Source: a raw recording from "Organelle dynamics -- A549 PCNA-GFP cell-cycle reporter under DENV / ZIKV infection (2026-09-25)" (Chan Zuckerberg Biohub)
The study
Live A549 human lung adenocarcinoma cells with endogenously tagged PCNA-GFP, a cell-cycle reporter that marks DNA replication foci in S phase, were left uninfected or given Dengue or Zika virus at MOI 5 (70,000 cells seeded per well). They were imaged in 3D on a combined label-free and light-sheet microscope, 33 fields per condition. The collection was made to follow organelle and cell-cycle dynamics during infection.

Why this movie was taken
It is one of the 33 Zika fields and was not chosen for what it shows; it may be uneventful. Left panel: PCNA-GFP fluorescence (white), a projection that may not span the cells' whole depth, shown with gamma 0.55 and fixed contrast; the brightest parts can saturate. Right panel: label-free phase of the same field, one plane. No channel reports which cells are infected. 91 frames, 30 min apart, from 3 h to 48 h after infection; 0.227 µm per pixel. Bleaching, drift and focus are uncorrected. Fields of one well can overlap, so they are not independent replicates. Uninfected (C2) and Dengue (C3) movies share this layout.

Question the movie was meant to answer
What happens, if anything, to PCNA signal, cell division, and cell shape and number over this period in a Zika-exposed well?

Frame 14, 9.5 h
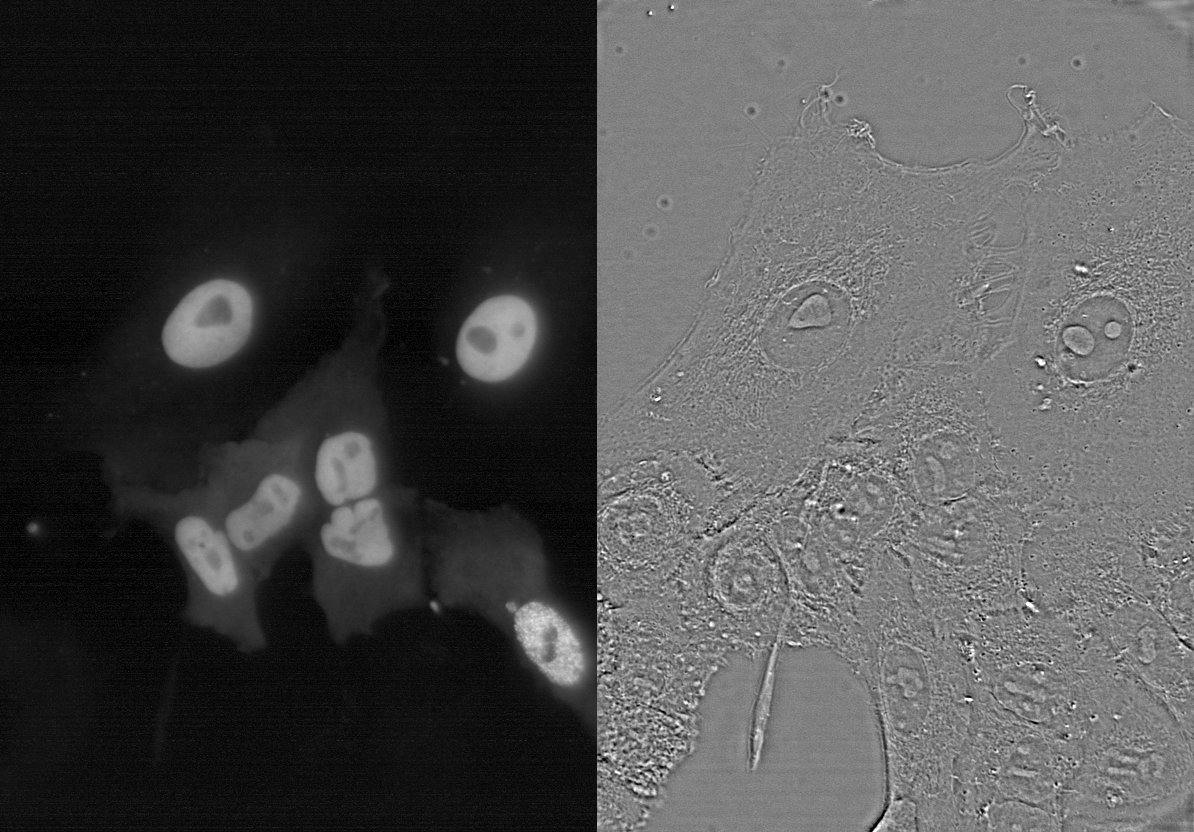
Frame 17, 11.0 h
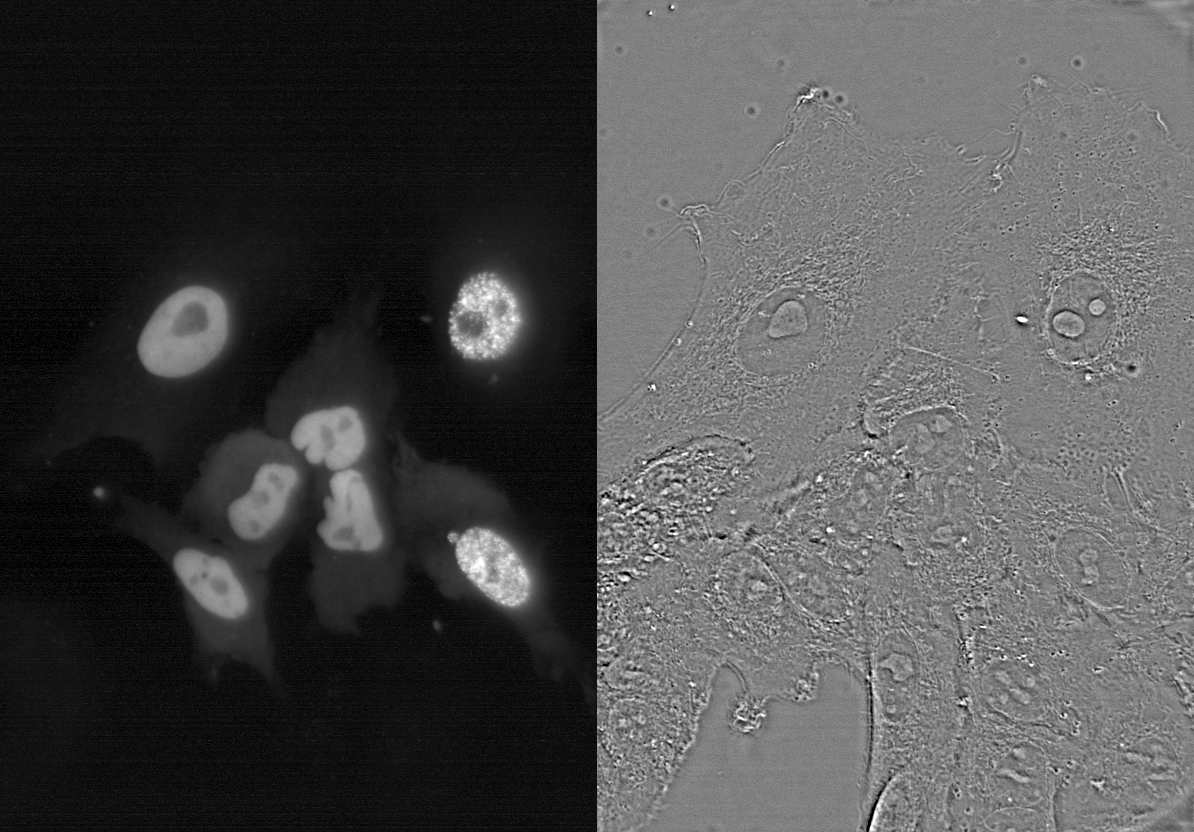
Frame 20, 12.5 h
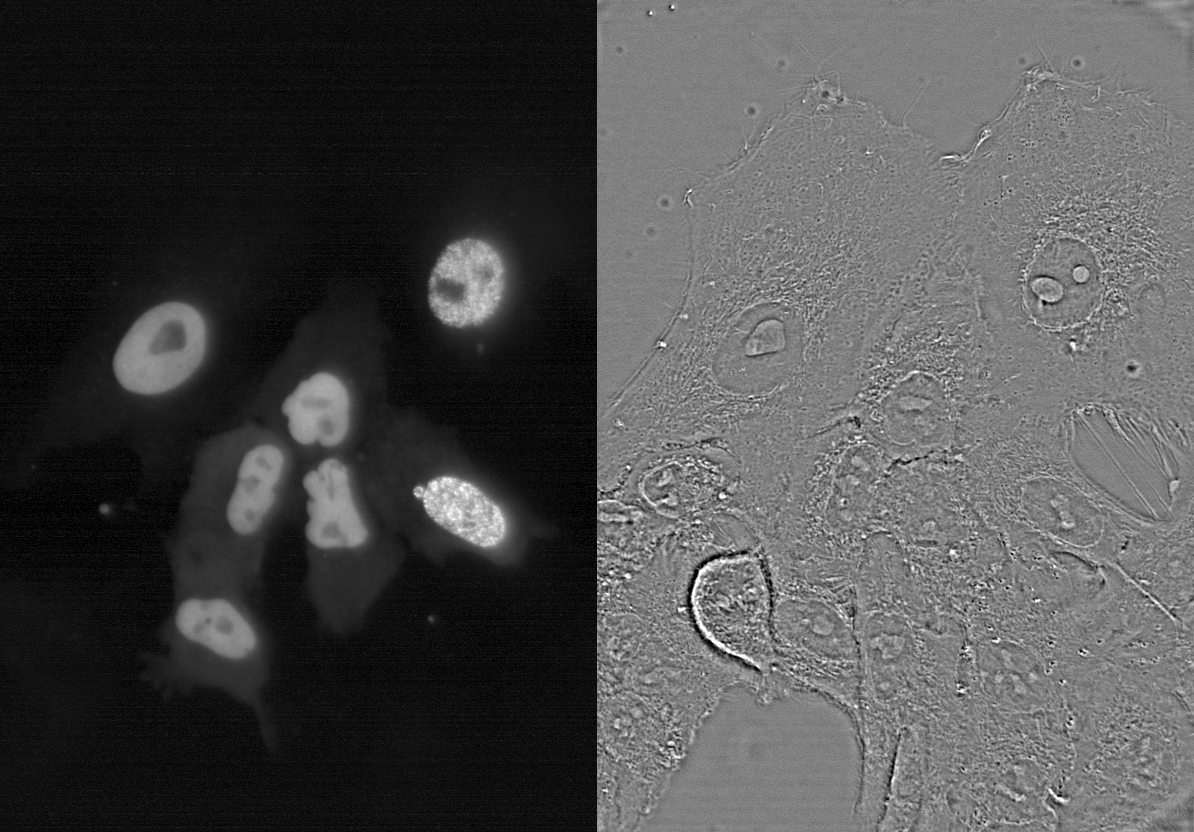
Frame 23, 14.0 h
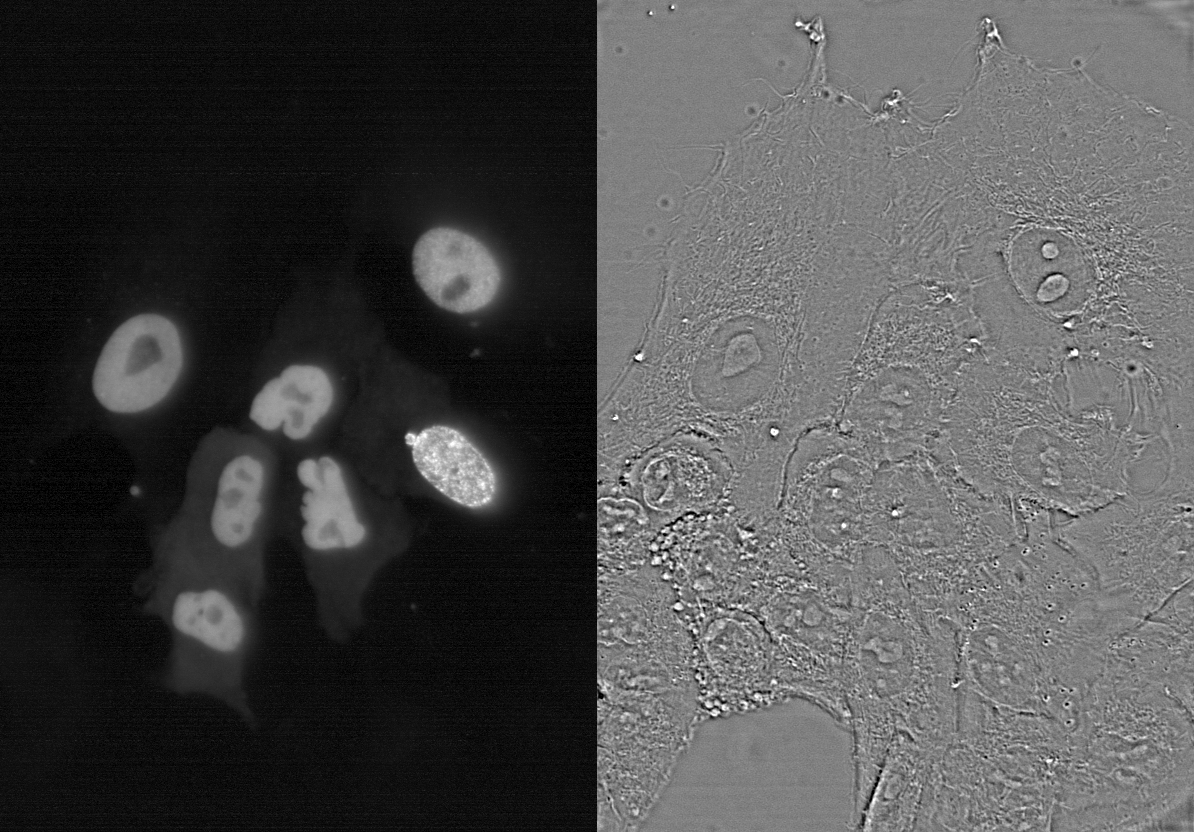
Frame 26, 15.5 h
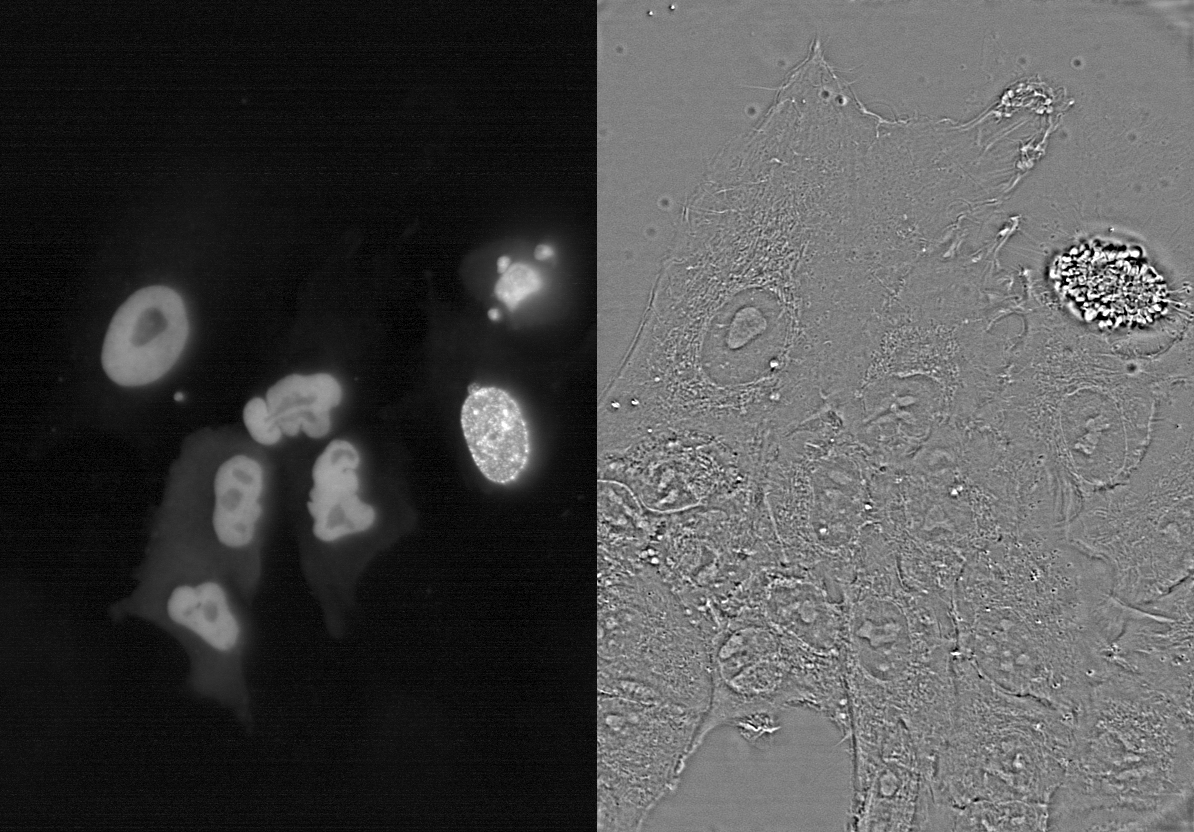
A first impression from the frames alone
Replication foci appear, fade within about 3 h, and the cell collapses about 1.5 h later. Seen: smooth nuclear PCNA becomes nucleus-wide bright foci by 10.5 h, the foci lose contrast through 12-13 h, and the nucleus is almost smooth at 14.0-14.5 h before shrinking and fragmenting by 15.5 h. A neighbouring S-phase nucleus stays sharply focal throughout. Known: completed S phases in this line, infected well or not, last about 15 h or more. Inference: origin firing was aborted, or the foci were a transient repair response, and either may have committed the cell to death. At 10-15 h after virus addition this is early for classical cytopathy, so pre-existing damage in a very large cell is a real alternative.

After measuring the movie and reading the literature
One cell stops copying DNA early, then dies
In a Zika-exposed well, one large cell of seven followed from the start of DNA copying lost most of its replication spots within about three hours and died about 1.5 hours later; whether copying truly stopped, and whether the virus was involved, was not tested.

What could not be tested comes first: no EdU, damage, caspase or viral marker exists for these cells, only one projection was available, and six of the hundred or so fields were examined. Cause is therefore open.

What is seen is one large spread cell in a Zika-exposed well. Its PCNA was smooth for seven hours, showed faint specks at 10.0 h and was focal across the nucleus at 10.5 h. Focus contrast in the nucleoplasm went from 0.034 to 0.151, fell to 0.065 by 13.0 h and then sat at about 0.046 for three frames. At 15.0 h the cell blebbed; by 15.5 h the nucleus was condensed and shedding fragments. A neighbouring S-phase nucleus stayed focal, which rules out bleaching and global defocus but not a local change of depth. Weak granules remain, at twice the earlier fine-scale texture, so the foci did not vanish entirely.

The sudden burst and first fading are ordinary. In 7 of 7 comparison nuclei, three of them uninfected, contrast fell 1.5- to 2.3-fold after the early peak and later recovered or held, in line with published live PCNA work. The target stayed in their range for 1.5 h, was lowest of eight at 2 h, and clearly left it by 3 h. One measurement goes against a normal beginning: its total nuclear PCNA declined from the first focal frames, while it rose in the two nuclei where I listed totals.

The best reading, at about 60%, is that S phase began and was cut short in a cell already on its way to apoptosis. That synthesis stopped is inference. That focus loss caused death is not supported: one other cell of this movie and one uninfected cell kept their foci until collapse.

Such a short episode was seen in 1 of 7 followed Zika onsets and 0 of 3 uninfected, and in none of the five other movies. Two sisters in another Zika field lost foci without a bright late pattern and died together, but after 10.5 and 12.5 focal hours. Completed S phases here can be about 12 h, so these sisters may simply have finished. Counts this small cannot link the event to Zika.

The record has no paper. The nearest opened work, an endogenous PCNA reporter study, gives the normal rise of granularity through S; what is left is a single exception followed by death. Rapid PCNA removal on fork stalling is known from drug work (abstract). The decisive step is to score short episodes and fate in all 33 fields per condition with the z-stacks, then stain matched cells.

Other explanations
1) S phase still running with weak foci, death coincidental; about 15%. For: normal contrast dips after onset; residual granules. Against: below 7 of 7 comparison nuclei, and total nuclear PCNA drops in the same step.
2) Transient repair foci; about 10%. For: large nucleus smooth for 7 h, short episode. Against: specks one frame before, then a burst, as in nuclei that went on to complete S phase (Z2, Z4). Not tested by any damage marker.
3) Faulty S entry from the outset (aborted origin firing, the first reader's reading); about 10%, raised from my first draft. For: total nuclear PCNA declined from the first focal frames, unlike Z2 and Z4; target already lowest of 8 at 2 h. Against: contrast within range to 1.5 h.
4) Local depth or flattening artefact; about 5%. For: single projection, area grows 6064 to 6637 px in frames 21-24. Against: edge sharpness unchanged, though that is a weak test.
That focus loss triggered death is unsupported: of five S-phase or late-S deaths examined, three lost foci first (target and two sisters) and two kept foci until collapse, one in this same movie (frames 58-81, collapse f82) and one uninfected (collapse f77). This was not a full census of deaths.

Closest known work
Nearest opened: PMC5464964 (passages): endogenous mRuby-PCNA reporter; granularity is low in G1/G2, rises through S and peaks at its end. Same marker and metric logic. Left as new: one cell in which granularity falls within 3 h and the cell then dies.
PMC3447815 (passages): live endogenous PCNA in HeLa; smooth to speckled at S entry, individual focus intensity falls over time, late S has few large foci. Same entry pattern; uninfected, no deaths in the passages read.
PMC9093132 (passages): Zika in neural progenitors gives DNA damage (gammaH2AX clearest at 21 and 24 h) without Chk1/Chk2 activation, and mitotic catastrophe. Other cell type and mode of death; no PCNA foci in the passages read.
PMC9431523 (passages): impedance kinetics of Zika cytopathic effect in A549, population level; no cell-cycle data in the passages read.
PMC11765805 (not opened; abstract): hydroxyurea causes rapid PCNA removal from foci in live cells, with restart. Same kind of event by drug.
PMC7619400 (not opened; abstract): unrestrained replication depletes PCNA/RFC, S phase does not finish and cells die; no virus.

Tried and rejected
Whole-nucleus texture was contaminated by nucleolar edges, so I re-measured with nucleoli masked. The frame 58-63 burst in a lobed nucleus of the same movie looked like another short episode, but it keeps foci to frame 81; the track was merged and cut. Automatic exit scoring gave 10 completed Zika, 11 uninfected and 5 Dengue exits with a late peak of at least 0.175, plus target and two sisters; one uninfected exit was a merged track. I set aside fragments of dead cells, a Dengue exit at f50 (already apoptotic), the uninfected f77 death, and a weakly focal Zika nucleus in C_4_0113 (exit f50, peak 0.096), which I did not inspect frame by frame. Many exits lack an observed onset, so the short-episode comparison rests on 7 Zika and 3 uninfected onsets only. My first draft called the first 2 h indistinguishable from normal entry and treated the sisters as repeats; both were too strong and are withdrawn.

